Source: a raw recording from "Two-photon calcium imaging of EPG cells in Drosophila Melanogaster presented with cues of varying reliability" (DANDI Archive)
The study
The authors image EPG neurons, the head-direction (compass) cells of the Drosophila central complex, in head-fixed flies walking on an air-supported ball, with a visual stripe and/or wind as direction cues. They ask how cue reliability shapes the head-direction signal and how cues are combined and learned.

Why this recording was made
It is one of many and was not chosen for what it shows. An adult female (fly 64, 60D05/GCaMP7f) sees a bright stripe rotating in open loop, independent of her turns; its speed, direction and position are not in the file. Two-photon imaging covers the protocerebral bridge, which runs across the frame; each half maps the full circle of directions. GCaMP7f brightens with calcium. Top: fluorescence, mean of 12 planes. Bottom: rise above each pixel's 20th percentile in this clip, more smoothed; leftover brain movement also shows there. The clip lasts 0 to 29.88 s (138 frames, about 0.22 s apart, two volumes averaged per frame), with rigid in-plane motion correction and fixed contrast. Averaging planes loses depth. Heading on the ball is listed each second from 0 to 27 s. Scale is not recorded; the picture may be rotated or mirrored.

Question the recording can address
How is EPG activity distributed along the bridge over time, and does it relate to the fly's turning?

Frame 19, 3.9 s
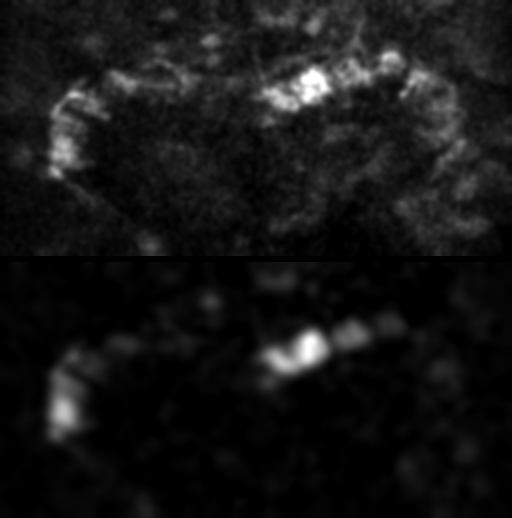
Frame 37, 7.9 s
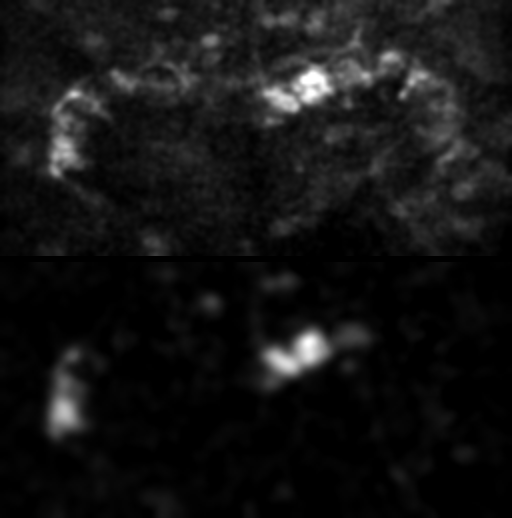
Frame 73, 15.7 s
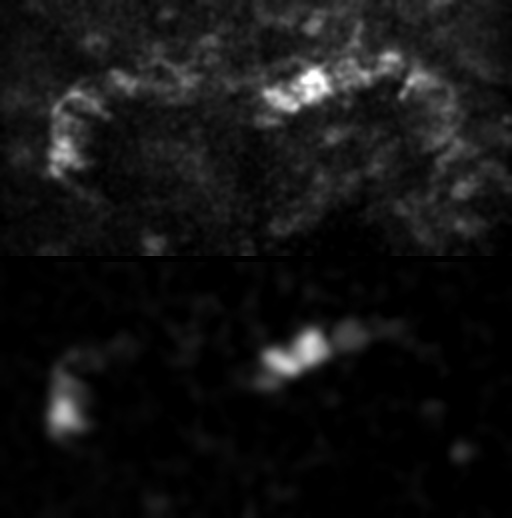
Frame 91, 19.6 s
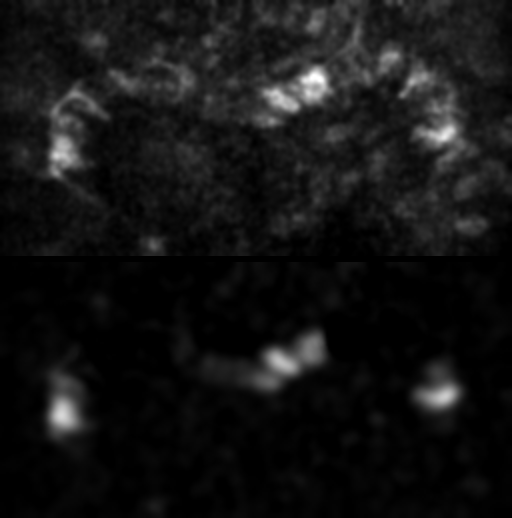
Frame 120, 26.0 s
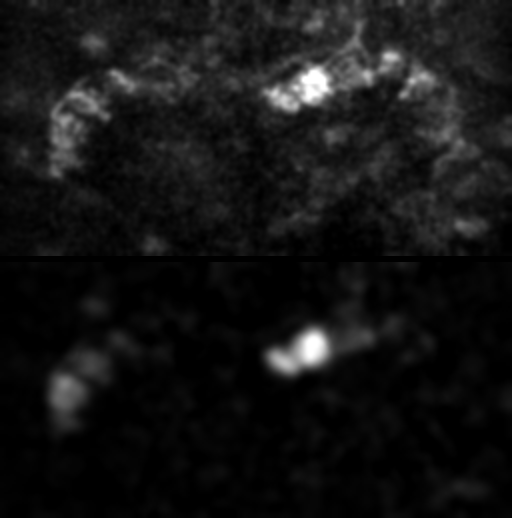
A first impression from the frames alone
The bump often slips backward by about a glomerulus late in the dwell, and this slip seems to predict how it leaves the seam. Frames: the bump first creeps closest to the seam (3.3, 7.2, 10.9, 15.3, 26.6 s). It then shifts back, as the next outward glomerulus relights against the direction of travel (3.9, 7.9, about 12.0, 15.7-16.1, 27.3-27.5 s). Those dwells end in snap-backs (4-5 and 27.5-28 s) or mixed hops (8.7, 12.4, 16.6 s). The dwell before the smooth crossing (18.8-19.6 s) shows no slip, and the one before 23.6 s shows little. A plain 'hold the last heading' account predicts no systematic slip. Inference: when the stripe is weak or unseen, the compass may fall back on self-motion. From established knowledge, a stripe moving one way and a fly turning the same way to follow it push the bump in opposite directions, so following turns could drag the bump backward once visual drive drops. Alternatively, the reappearing stripe begins to pull from the backward side. With seven dwells, the link between slip and route is suggestive only.

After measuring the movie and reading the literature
Fly compass often slips backward after stalling
In one fly watching a stripe circle around her, the brain's compass signal stalled once per lap, and in five of seven complete stalls it slid back slightly, at a similar moment of the lap, before moving on in various ways.

EPG neurons hold the fly's sense of direction as a bump of activity on a ring, laid out twice along the protocerebral bridge. Here a stripe circles the fly whatever she does, and the bump repeats its course every 3.9 s. It sweeps quickly through part of the ring, then slows for nearly half a lap.

What could not be tested comes first: stripe angle is not in the file, heading is listed once a second, and only one fly gave a usable circling bump. The cause is inferred.

The slip is seen. In five of seven complete dwells the bump reaches its furthest point and then moves back, by 0.6-0.8 glomerulus in the three where it is separate from the exit. Both bridge halves show it. The neighbour behind brightens as the leading glomerulus dims, and a shifted bump fits the first four slips better than an old bump fading beside one at the commonest landing site. A landing site farther round was not tried. Frame shifts are too small to explain it, and it lies in bright glomeruli, so plane averaging is an unlikely source; pairing volumes limits timing to 0.22 s.

The link to exit route is weaker. Five slips led to two backward returns, one jump and two mixed crossings. Two dwells without a slip went forward, one of them diffusely. Slip does not choose a direction, and in the two backward exits it is simply their start.

Slip onsets lie within 0.15 s of one another in the lap, one of the five placed by eye. This suits an event tied to the stripe, perhaps its return to a useful part of the visual field. Yet the dwell is wider than the zone usually treated as unseen, and turning is also roughly tied to the lap.

A second movie of this fly, with the bump circling the other way, has one interval in which listed heading changed by no more than 4 degrees. The bump slipped at 11 s and then ran back by more than two glomeruli. Turning is therefore not necessary. That movie also counts against a neat rule: a paused slip is clear in two of seven laps, and backward steps occur at other stages. Meanwhile, in the first movie heading fell more in all five slip dwells than in the two others, so turning may still bias the outcome.

The nearest opened work is a bridge model in which the bump persists, then slides or jumps to a new cue (PMC5306390). What remains new is a small, repeatedly timed backslip with varied exits, in one fly. The source's Extended Data Fig. 7 could not be seen and might show it.

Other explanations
1. Self-motion drag from following turns (about 15% alone; about 40% that it contributes to direction). For: interpolated heading change from 1 to 2 s after the lap reference is -21, -15, -13, -33, -11 degrees in the five slip dwells and +1, -5 in the two without (complete separation, post hoc exact p = 1/21). These equal 0.25-0.7 glomerulus, near slip size. Sign of effect is inferred from net turning and bump direction reversing together across the two movies of this fly; it was not measured. Against: the still interval in the sister movie. Turning is itself roughly lap-periodic, so lap timing does not exclude it.
2. Fading old bump plus new bump at landing (about 10% for the slip). Against: template fits for a landing near index 5-6. Open: landing at index 7-8 was not tried, and two 0.11 s volumes are averaged per frame. Widespread activity at 8.7, 12.4, 16.6 and 23.8 s suits this for the later hop.
3. Uneven or missing outer glomeruli after plane averaging (about 5%). Against: slip is in bright glomeruli of both halves.
4. Movement, noise or calcium decay (under 5%). Against: small residual shift in the frame plane (movement in depth cannot be measured after plane averaging), and a neighbour brightens.
5. A gap in the display: one top-row panel was missing on the fly's right. About 10%; untestable without stripe angle.

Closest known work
Nearest opened: PMC5306390 (passages), a bridge model that also summarises Seelig & Jayaraman: the bump persists without a cue and slides or jumps to a new one. Same: hold, then slide or jump. Left as new: a small backward slip at a repeatable lap phase in real EPG imaging, with varied exits, in one fly.
PMC7419142 (passages): models with abrupt, gradual and mixed transitions for large heading changes. Same: more than one way to move. Differs: simulated step changes.
PMC9729112 (passages): open-loop bar at about 18 deg/s; positions 150-210 degrees excluded as unseen. Differs: no slip in passages read.
PMC5440168 (passages): cue jumps reset the bump; self-motion moves it in darkness. Differs: no open-loop dwell in passages read.
PMC12724720: methods passages only, nothing on slip. PMC12321575: source, above. PMC4704792, recalled from memory, could not be opened. PMC11349202: no match to the words searched.

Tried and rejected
Went against the reading: slip does not predict backward exit (2 of 5); the 23.8 s no-slip exit was itself diffuse; backward steps also at 2.1-3.0 s of the lap (17-20%) and at other stages in the sister movie (6.5, 18.1, 25.1 s); heading loss separates slip from no-slip dwells.
Rejected: landing near index 5-6 as one part of a two-position mixture for the first four slips; in-plane movement in the slip frames tested; turning as a necessary cause of backward return (1 still interval).
Failed: replication in flies 62 and 65; detector missed the 27.26 s onset.
Not run: mixture with landing at index 7-8; formal phase test in the sister movie; threshold check on onset detection. 
Ten searches found no report of lap-locked backslip; the search covers titles and abstracts only.

